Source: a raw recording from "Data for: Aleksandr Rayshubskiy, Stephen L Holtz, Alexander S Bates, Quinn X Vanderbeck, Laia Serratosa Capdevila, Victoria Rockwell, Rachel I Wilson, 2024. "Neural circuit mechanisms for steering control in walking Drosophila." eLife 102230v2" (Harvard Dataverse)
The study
The authors study the neural circuits that control steering in walking Drosophila. This part of the deposit holds 177 two-photon trials of the central complex, from four experimental and four control flies. File labels suggest GCaMP6f in E-PG compass neurons, with pump puffs (presumably ATP) meant to activate P-EN1 neurons through the channel P2X2.

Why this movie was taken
It is one trial from control fly 01, inferred to carry the P2X2 transgene without the P-EN1 driver, and to be tethered on a ball. Top: green is channel 1 (inferred GCaMP6f), magenta the red detector (source unknown). Bottom: green dF/F of the same field, black-red-yellow-white for 0 to 2.0, relative to each pixel's 20th percentile. 250 frames, 0.2421 s each, cover 60.5 s. Pulses inferred to be puffs come at 2.2, 12.4, 23.0, 33.4, 42.5, 52.1 and 56.7 s; substance, dose and site are not recorded. Each frame averages 3 volumes of 16 planes (nominal step 4 µm), so depths overlap. It is spatially smoothed, without motion correction, so brain movement can also change dF/F. Neuropil, orientation and pixel size are not given; walking is not shown.

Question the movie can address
In a control fly, how does the green signal vary in place and time, and does it change in any way around the puffs?

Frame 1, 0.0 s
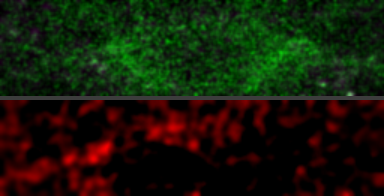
The system is the fly's heading compass. E-PG neurons link wedges of the ellipsoid body to glomeruli of the protocerebral bridge, and in other work their activity forms a bump that tracks heading, appearing once in the ellipsoid body and once in each half of the bridge. P-EN1 neurons receive E-PG input in the bridge and project back to the ellipsoid body with an offset, which rotates the bump as the fly turns. ATP would depolarize P-EN1 cells carrying P2X2, a cation channel, and so displace the bump. This control presumably lacks the driver, so puffs should not excite P-EN1 through P2X2. Any puff-locked change would need another cause, such as pressure, brain movement, endogenous ATP receptors or the fly's own turning.

Now, before the first pulse, GCaMP6f labels two diffuse, roughly mirror-image arms flanking a dimmer midline. These are probably E-PG neurites, perhaps in the bridge, though the neuropil is unconfirmed. Much of both arms sits near baseline in dF/F, so the E-PG neurites there are probably in a low-calcium state for this trial. The modest rises lie mainly beside one arm and between the two, where resting fluorescence is weaker, so noise or displacement could produce them. No distinct compass bump can be identified yet.

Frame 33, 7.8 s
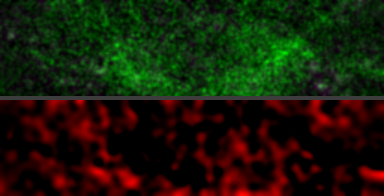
E-PG neurites in one arm probably had a brief calcium rise before any puff. At 1.2 s GCaMP6f brightened across the lower, medial part of that arm, with dF/F near 1 at its core. The rise drifted outward along the arm by about 1.9 s and was mostly gone by 2.7 s. A short burst of E-PG firing fits this, perhaps the compass bump passing as the fly turned, though walking is not shown. Starting before the 2.2 s pulse, the rise cannot be a puff response.

After the pulse, neither arm shows a sustained rise for two seconds. A weak rise near the midline at about 4.6 to 5.6 s is too faint to establish a moving bump. At 7.0 to 7.5 s the opposite arm's lower, medial part flickered up, again to a dF/F near 1 at its core. Nearly 5 s after the pulse, this is more likely a second spontaneous event than a direct response to ATP. A thin streak along that arm's outer border comes and goes as the red-detector puncta slip back and forth, so it is mostly tissue displacement.

The one-sided rises give no support to the bridge reading, where paired bumps are expected. The arms also nearly join below, so the ellipsoid body remains possible.

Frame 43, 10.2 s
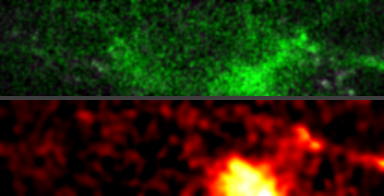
E-PG neurites in the lower, medial part of one arm, opposite the one that rose at 1.2 s, have switched into strong, sustained activity, the clearest candidate for a compass bump so far. Only a faint rise is present there at 8.5 s. By 9.0 s GCaMP6f is bright and dF/F reaches the top of the scale in a compact patch, which persists through 10.2 s. GCaMP6f decays within a fraction of a second to about a second, so these cells are probably still firing. Brain movement alone is unlikely: the other arm stays near baseline, and the red detector shows no matching patch. Thin streaks at the arm's outer end and beyond it fluctuate, however, and may partly reflect displacement.

Onset comes over 6 s after the first pulse and before the second, so this is probably spontaneous, perhaps a heading change or renewed walking. The patch barely moves, suggesting a stable heading if it is the bump. It is cut off by the field's lower edge, and no mirrored partner appears, so the neuropil remains unsettled.

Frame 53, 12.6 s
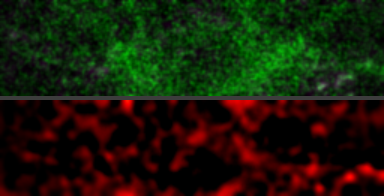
E-PG neurites in the active patch have returned to near baseline, ending the burst before the second puff. dF/F roughly halves between 10.2 and 10.7 s, a speed compatible with firing dropping sharply and GCaMP6f unbinding calcium. A weaker residue lingers at the lower edge through 11.4 s, probably reduced firing rather than indicator decay alone, and little remains by 12.1 s. The puff at 12.4 s therefore cannot have ended it.

No comparable patch appears elsewhere in either arm, so the activity was not visibly handed to neighbouring wedges or glomeruli, as it would be if a bump rotated within view. The bump may have moved beyond the cropped edge or imaged depth, or E-PG activity may have fallen, perhaps as walking stopped.

At 12.6 s, just after the puff, neither arm shows a strong calcium rise. The thin streak beyond the active arm and nearby red-detector puncta shift slightly, probably from tissue movement. This is too early to exclude a delayed response.

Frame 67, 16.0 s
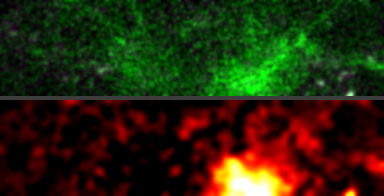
E-PG neurites in the lower, medial part of the same arm have fired up again, after both arms stayed quiet for over two seconds following the 12.4 s puff. dF/F remains near baseline through 14.8 s. At 15.1 s a weak rise appears along the lower edge between the midline and this arm, by 15.3 s it has concentrated in the arm, and by 16.0 s it is saturated and has widened up into the arm. GCaMP6f also brightens more weakly farther along this arm, while the opposite arm does not rise. This suggests a bump entering from beyond the cropped edge near the midline, or E-PG cells being recruited there.

The brain also slips toward the field's lower edge at about 15.6 s, and the red-detector puncta dim, but the calcium rise had already begun and outlasts the slip.

The lag of about 2.7 s is long for direct channel gating by ATP, and similar activity arose over 6 s after the first puff. Spontaneous activity, perhaps the fly returning to a similar heading, is therefore more likely, though a slow puff effect remains possible. A small hot spot at the edge beyond this arm coincides with a red-detector punctum and is probably movement.

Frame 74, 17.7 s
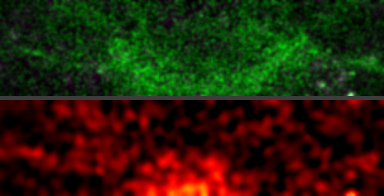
E-PG activity probably shifted from the lower, medial part of the active arm to the midline, the clearest movement so far that resembles a travelling compass bump. The patch stays saturated and nearly stationary through 16.5 s, then weakens sharply by 17.0 s as its centre moves medially. By 17.7 s the original site has mostly fallen quiet, while a broader rise, with dF/F near 1, straddles the midline and GCaMP6f links the two arms in a shallow arc.

A turn could drive this handover between neighbouring E-PG cells. The lower peak may reflect weaker firing, blurring during movement or activity beyond the lower edge. Red-detector puncta barely move, arguing against a large sideways shift, but not a change in depth. Thin outer streaks fade on one side and appear faintly on the other, so some movement may contribute.

A single patch reaching the midline favours the ellipsoid body, without proving it. With no new puff since 12.4 s, the shift is probably spontaneous.

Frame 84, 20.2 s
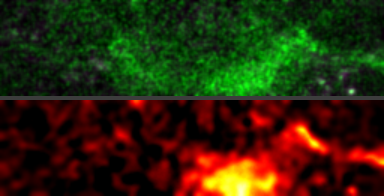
E-PG neurites in the lower, medial part of the previously active arm have fired up again, after the activity that reached the midline died down. The midline rise faded until only weak patches remained there and in the opposite arm at 18.5 s. Calcium then climbed in the arm by 19.0 s, saturated dF/F at 19.4 s and stayed high, slightly weaker, through 20.2 s without moving much. The opposite arm stayed near baseline.

Recurrent excitation and broad inhibition would concentrate firing in one group of E-PG cells, as in other work. No sweep from the midline back into the arm is visible, so the route is open: the bump may have turned back below the field, gone on around a ring outside it, or weakened and re-formed.

The brain slips toward the field's lower edge at 19.0 s, and the red-detector puncta nearly vanish, but they return by 19.7 s while the patch persists, so movement alone is unlikely. The streak beyond the arm's outer tip may still be displacement. No puff falls here; the last was about 7 s earlier, favouring spontaneous activity.

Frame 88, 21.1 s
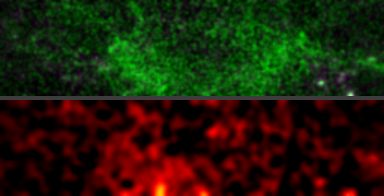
E-PG activity has probably crossed from the long-active arm into the opposite one, the furthest shift so far and that arm's first clear rise since 1.2 s. The old patch is still strong but narrower at 20.4 s and down to about half by 20.7 s. At 20.9 s only a weak, diffuse rise spans the midline, and by 21.1 s GCaMP6f is brighter along the opposite arm, with the highest dF/F at its lower edge.

This sequence fits a turning fly moving the compass bump through neighbouring E-PG cells. Fast movement would keep calcium low at each site, though the brightest part may also lie below the field.

The outer streaks fade as the first patch does, so they could include E-PG neurites active with it rather than only displacement. Red-detector puncta dip slightly by 21.1 s, so some movement contributes, but opposite changes in the two arms are hard to explain that way. The shift precedes the 23.0 s puff.

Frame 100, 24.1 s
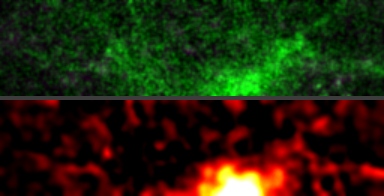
E-PG neurites in the long-active arm have fired up strongly again, this time shortly after a puff. The opposite arm held a weak, flickering calcium rise until about 23.3 s, just past the 23.0 s puff. By 23.6 s that arm had fallen quiet and GCaMP6f had risen in the lower, medial part of the long-active arm, with dF/F near 1, saturating by 24.1 s. This switch within about a frame fits one bump kept single by inhibition.

The lag of about 0.6 s after the puff would allow a fast response, such as a turn provoked by the pressure. However, the same site activated repeatedly without a puff, and neither earlier puff was followed so quickly, so coincidence is at least as likely. The brain slips toward the field's lower edge only after 23.6 s, when the red-detector puncta fade, so movement cannot explain the onset.

The opposite arm's rise lasted over two seconds without strengthening, which weakens my earlier idea that fast bump movement kept it low; the bump may have been mostly outside the field, or weak.

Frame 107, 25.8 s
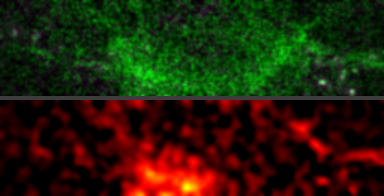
E-PG activity has crossed the midline into the opposite arm, this time as a nearly continuous sweep, the clearest travelling compass bump so far. The saturated patch weakens without moving much until 24.5 s. Its centre then shifts medially by 24.8 s and reaches the midline at 25.3 s. At 25.5 s dF/F is broad and weak across both sides, and by 25.8 s it gathers in the opposite arm's lower, medial part, peaking near 1 to 1.5.

During a turn, the fly's own P-EN1 neurons probably excite E-PG cells ahead of the bump [PMC5440168] while inhibition silences those behind. Red-detector puncta stay nearly in place after 24.5 s, so sideways brain movement cannot explain this. One patch crossing with no visible partner further favours the ellipsoid body.

The sweep begins about 1.5 s after the puff, but the 20.4 to 21.1 s crossing had no recent puff, so a spontaneous turn remains plausible. The streak at the first arm's outer tip loses most of its signal as the patch leaves, which fits a neurite active with it, whereas the streak beyond the tip follows tissue movement.

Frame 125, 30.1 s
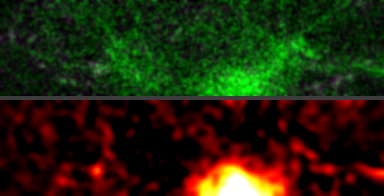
E-PG activity died away in the opposite arm, and the long-active arm then fired up strongly again about 7 s after the last puff. The bump that crossed over did not strengthen: dF/F in that arm's lower, medial part stayed modest and fluctuating through 27.9 s, then fell near baseline from 28.4 s. Calcium began to rise in the long-active arm at 29.6 s. By 30.1 s, GCaMP6f is bright and dF/F saturated at its lower, medial end, reaching toward the midline.

Near silence in between means no continuous return is visible. The bump may have weakened and re-formed, as it can when a fly stops and resumes walking, or travelled outside the imaged field.

The bright red-detector puncta beside the arm vanish at 30.1 s as the brain slips toward the field's lower edge. The calcium rise was already strong at 29.9 s with the tissue in place, so movement did not create it; the fly may instead start moving as its compass neurons fire. With no recent puff, this is probably spontaneous.

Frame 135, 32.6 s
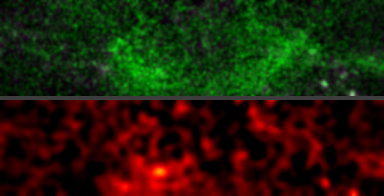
E-PG activity held in the long-active arm for about two seconds, then probably passed to the opposite arm, well before the 33.4 s puff. The patch broadens and shifts slightly outward by 30.6 s, stays saturated through 30.9 s, then fades and drifts medially, with dF/F near 1 to 1.5 at 32.1 s. At 32.3 s a weaker rise briefly spans the midline, and by 32.6 s the patch is gone and GCaMP6f rises weakly in the opposite arm's lower, medial part. Gradual weakening followed by a quick passage across the midline fits a compass bump leaving during a turn, although the new rise is much weaker.

Red-detector puncta return by 30.6 s while the patch strengthens, so the brain slip near onset cannot explain this burst. They stay in place at 32.6 s as the patch vanishes, so its loss is probably a real calcium drop.

A spot at the arm's outer tip brightens from 30.6 s and disappears with the patch while the tissue stays put, so it is probably a neurite of co-active E-PG cells.

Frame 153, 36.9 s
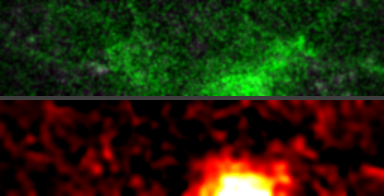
E-PG activity stayed weak through the 33.4 s puff, then reignited abruptly in the long-active arm about 3 s later. The opposite arm's faint rise dipped near baseline at 34.0 s, partly returned at 34.7 and 35.5 s and never strengthened, so the dip is too small to call a puff effect. The long-active arm was still quiet at 36.2 s, began to rise at 36.4 s as the opposite arm fell quiet, and by 36.9 s dF/F saturates at its lower, medial end and GCaMP6f brightens more modestly along the arm.

No sweep across the midline is visible, so the bump probably re-formed or entered from outside the field. The delay is long for ATP gating. Strong bursts here have followed the four puffs at very different lags, from over 6 s to about 0.6 s, and have also begun far from any puff, which favours spontaneous activity.

The brain slips toward the field's lower edge at about 36.6 to 36.9 s, dimming the red-detector puncta, but the calcium rise starts just before it. Fly movement could accompany E-PG firing without creating the signal.

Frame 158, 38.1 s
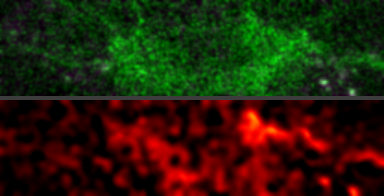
E-PG activity left the long-active arm again and probably began to pass through the midline toward the opposite arm. The patch stays saturated through 37.2 s, weakens in place to a dF/F near 1.5 by 37.7 s, then collapses by 37.9 s into a broad, weak rise reaching the midline. By 38.1 s, GCaMP6f is faintly raised through the opposite arm's lower, medial part.

Red-detector puncta are back by 37.2 s, with the patch still saturated, and persist as it fades, so both the burst and its loss are probably real calcium changes. No puff has come since 33.4 s, which favours a spontaneous turn.

The opposite arm again responds weakly, as after earlier crossings. If this is a ring, the bump may continue out of view and later re-enter the first arm, but that is a guess.

The new rise at this arm's upper, inner edge is probably calcium in other E-PG neurites, because the tissue hardly moves as it appears. A depth shift could still sharpen the thin outer streaks that show in dF/F.

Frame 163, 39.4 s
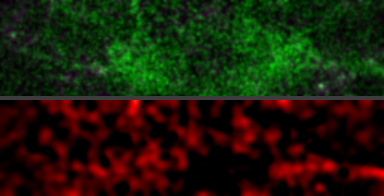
E-PG activity did not complete a strong handover to the opposite arm; both arms are again mostly weak by 39.4 s. The long-active arm briefly regained a modest calcium rise at its upper, inner edge and lower end at 38.4 s, mostly lost at the lower end by 38.6 s. The opposite arm's weak rise then gathered in its lower, medial part through 39.1 s before dispersing, while the lower midline fell near baseline. A weak bump could have crossed, with its peak outside the field, or E-PG firing may simply have dropped as the fly slowed.

Red-detector puncta stay nearly fixed through 38.9 s, so the upper, inner patch's partial fading by 38.6 s is probably real calcium loss, further supporting E-PG neurites there. The outer streak instead persists with the puncta, fades as they dim at 39.1 s, and reappears displaced at 39.4 s, which points to tissue movement. No puff falls in this interval.

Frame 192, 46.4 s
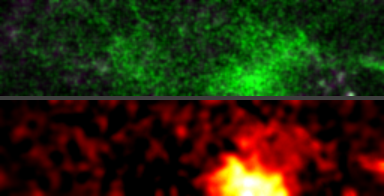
E-PG activity swept outward through the opposite arm after the 42.5 s puff, then switched to a strong burst in the long-active arm. After 39.4 s the opposite arm regained a moderate calcium rise, with dF/F up to about 1 at 40.6 and 41.8 s. It was already fading by 42.0 s, so the puff did not start its loss. At 44.2 s a new weak rise appears near the midline. By 45.0 s it sits in the opposite arm's lower, medial part, and by 45.4 s it is fading farther out, a course that fits a compass bump travelling along the arm. Both arms are nearly quiet at about 45.7 to 45.9 s. The long-active arm then ignites at 46.2 s and saturates dF/F by 46.4 s. This alternation fits one bump kept single by inhibition, although its route back was not visible.

The burst began about 3.6 s after the puff. Similar delays followed the 12.4 and 33.4 s puffs, so a slow, perhaps behavioural effect deserves more weight than I gave it, though the other puffs and unprompted bursts do not fit.

The brain slips toward the field's lower edge just before the burst and returns as it saturates, so movement may accompany it, but the opposite changes in the arms favour real calcium activity.

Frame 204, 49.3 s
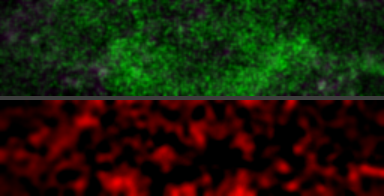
E-PG firing in the long-active arm peaked and then died away in place, without a visible handover to the opposite arm. dF/F saturates over a wider patch at 46.9 s, falls to roughly 1 to 1.5 by 47.4 s, keeps weakening at the same site through 47.9 s and is near baseline by 48.8 s. This decline over more than a second is probably slower than GCaMP6f decay alone, suggesting that firing tapered off. The bump may have collapsed as the fly stopped, or slipped below the field. The opposite arm's faint lower, medial rise at 49.3 s is barely above the flicker, so it does not establish a crossing.

Red-detector puncta sharpen at 46.9 s and persist through 48.8 s, so the fall is probably real calcium loss. The outer-tip streak appears with the puncta yet fades with the patch, so movement and calcium may both contribute. The decline begins over 4 s after the 42.5 s puff and ends before the next, so it is probably spontaneous.

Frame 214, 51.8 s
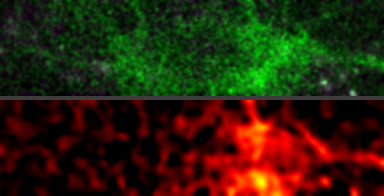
E-PG neurites in the long-active arm have fired another strong burst, and by 51.8 s the activity has spread into the arm's upper, inner part. Both arms are near baseline through 50.1 s. A faint rise appears at this arm's lower, medial end at 50.5 s, saturates dF/F by 51.0 s and stays high at 51.3 s, while the opposite arm remains quiet. At 51.8 s the lower patch has dropped to roughly 1.5, as GCaMP6f brightens higher up and along thin processes reaching the field's upper edge and the arm's outer side. The bump may be moving along this arm, or calcium may be rising in branches of the same cells.

Red-detector puncta dim during the peak but are back by 51.8 s, close to where they lay at 50.1 s without any such upper rise. Sideways displacement alone is therefore unlikely, although a depth shift could sharpen the thin processes.

The burst begins about 8 s after the 42.5 s puff and precedes the 52.1 s one, so it is probably spontaneous.

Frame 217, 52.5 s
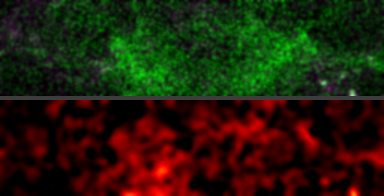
E-PG activity has left the long-active arm and probably passed to the opposite one, in a handover already under way before the 52.1 s puff. dF/F in the first arm had fallen from its peak by 51.5 s and collapses further between 51.8 and 52.0 s, leaving weak calcium spread over both arms. By 52.2 s GCaMP6f gathers in the opposite arm, and by 52.5 s a modest rise, near 1 at its core, sits in its lower, medial part. This fits a turn moving the bump, with inhibition silencing the cells behind.

Because the first arm was declining well before the puff, the puff did not start the handover, though it could have affected its end. Similar crossings without puffs make a spontaneous turn likelier.

So fast a drop is near the limit of GCaMP6f decay, so a depth change may contribute, although red-detector puncta stay nearly in place. The upper, inner spread I described at 51.8 s faded over about half a second with the tissue still, which fits real calcium decay. The thin processes flashed for only one frame, so a depth shift may have sharpened them.

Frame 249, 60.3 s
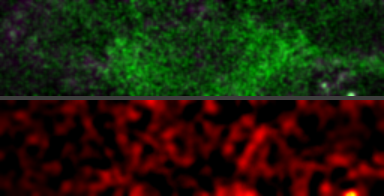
E-PG activity keeps alternating between the two arms to the end of the trial. The opposite arm's rise was mostly gone by 53.0 s, with weak flickers after. A new burst began at 54.9 s near the midline and the long-active arm's lower, medial end, and dF/F came near the top of the scale at 55.2 s. It faded from 55.4 s, and by 55.6 to 55.9 s GCaMP6f had risen in the opposite arm, a crossing completed in about half a second. This was the briefest burst so far, which fits a bump passing quickly during a turn.

The burst began about 2.8 s after the 52.1 s puff, roughly like several earlier delays. However, bursts recur every few seconds anyway. The opposite arm's rise was already declining before the 56.7 s puff, dipped briefly at 57.6 s and then held a broad, moderate level from 58.1 to about 60.0 s, while the long-active arm stayed quiet. No consistent puff response emerges, as expected without P2X2 in P-EN1.

At 60.3 s only a weak rise remains at the long-active arm's lower edge. The outer streak at 56.4 s and the final edge hot spot, which sits on a red-detector punctum, are probably movement.

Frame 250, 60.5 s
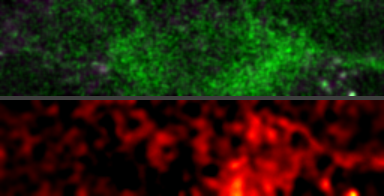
E-PG neurites in the long-active arm are probably starting another burst as the recording ends. In one frame, the weak rise at the arm's lower, medial edge strengthens to a dF/F near 1 and extends up into the arm, while GCaMP6f brightens modestly along it. The opposite arm stays near baseline, so activity again favours one side. Earlier bursts began at this same site, perhaps because the compass bump was returning or re-forming there, but a single frame cannot show whether this one would have saturated or faded.

Red-detector puncta remain visible and shift only slightly, so a large sideways movement is unlikely to explain the broad rise, though a small depth change could add to it. The hot spot still on the edge punctum is probably movement.

The rise comes about 3.8 s after the 56.7 s puff. That overlaps some earlier delays, but similar bursts arose without a recent puff, so it is probably spontaneous.

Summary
E-PG neurons form the fly's heading compass. In other work, recurrent excitation and broad inhibition maintain one activity bump, and P-EN neurons shift it during turns [PMC5440168]. Here GCaMP6f showed two E-PG arms, probably part of the ellipsoid body, though the neuropil is unconfirmed. One arm rose briefly at 1.2 s. The other arm's lower, medial part flickered at 7.0 s and then burst repeatedly, with dF/F at or near saturation around 9.0–10.2, 16.0, 19.4–20.2, 24.1, 30.1–30.9, 36.9, 46.4, 51.0 and 55.2 s. Two bursts faded in place (10.7–12.1 and 47.4–48.8 s). The others moved to or across the midline near 17.7, 21.1, 25.8, 32.6, 38.1, 52.2 and 55.6 s, with the clearest sweep at 24.5–25.8 s. Every visible crossing ran from the strong arm toward the weaker one, and a weak rise also travelled outward along the weaker arm at 44.2–45.4 s. At 60.5 s another rise was starting. The bursts survive correction for brain movement. The pattern fits a bump moving, mostly one way, and re-forming or re-entering the field, but walking is not shown.

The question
Mostly. The place and timing of E-PG activity are clear: strong bursts recur every 4 to 10 s in one arm and alternate with weaker rises in the other. No consistent puff response appears. The average change over the 2 s after a puff lies within what shifted puff times give. Strong bursts followed the first six puffs at lags from about 0.6 to 6.5 s, and the last was followed by a weaker rise at 60.5 s. Bursts at 19.0, 29.6 and 50.6 s began more than 6 s after any puff. Five of seven lags fall between 2 and 4 s, but shifting the puff times gives as many in about 7% of cases, so a slow, behavioural effect is neither shown nor excluded. Two other trials of this fly also show scattered lags. By contrast, in one trial of a fly inferred to carry P2X2 in P-EN1 (fly 23), all four puffs were followed within about half a second by a rise of about 2 s at one site. Seven puffs, an unrecorded dose and a cropped field cannot exclude small effects.

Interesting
1. E-PG activity was consistently stronger in one arm, and the same arm dominates in two other trials of this fly. The bump's peak may lie below the field on the other side, or GCaMP6f labelling or baseline may differ. I am confident of the asymmetry, not its cause. Imaging the whole neuropil while rotating a visual cue through all headings would test this.

2. E-PG bursts left across the midline in one direction but restarted in the strong arm without a visible return sweep (27.9–30.1 and 45.4–46.4 s). The bump may circle a ring whose other half is out of view, as in repeated turning one way, or it may collapse and re-form at a preferred heading. Confidence in the one-way crossings is fair; in the cause, low. Full-volume imaging with ball tracking, in darkness and with a cue, would separate these.

3. The brain slipped briefly toward the field's lower edge within about half a second of all nine strong burst onsets, more often than the roughly four expected by chance. The calcium rise came before the slip in several (23.6, 29.6 and 36.4 s), so movement did not create it; the fly may start a movement as E-PG firing shifts. Most slips came without a burst. The association is moderately convincing; a behavioural link is a guess. Imaging with leg and proboscis tracking would test it.

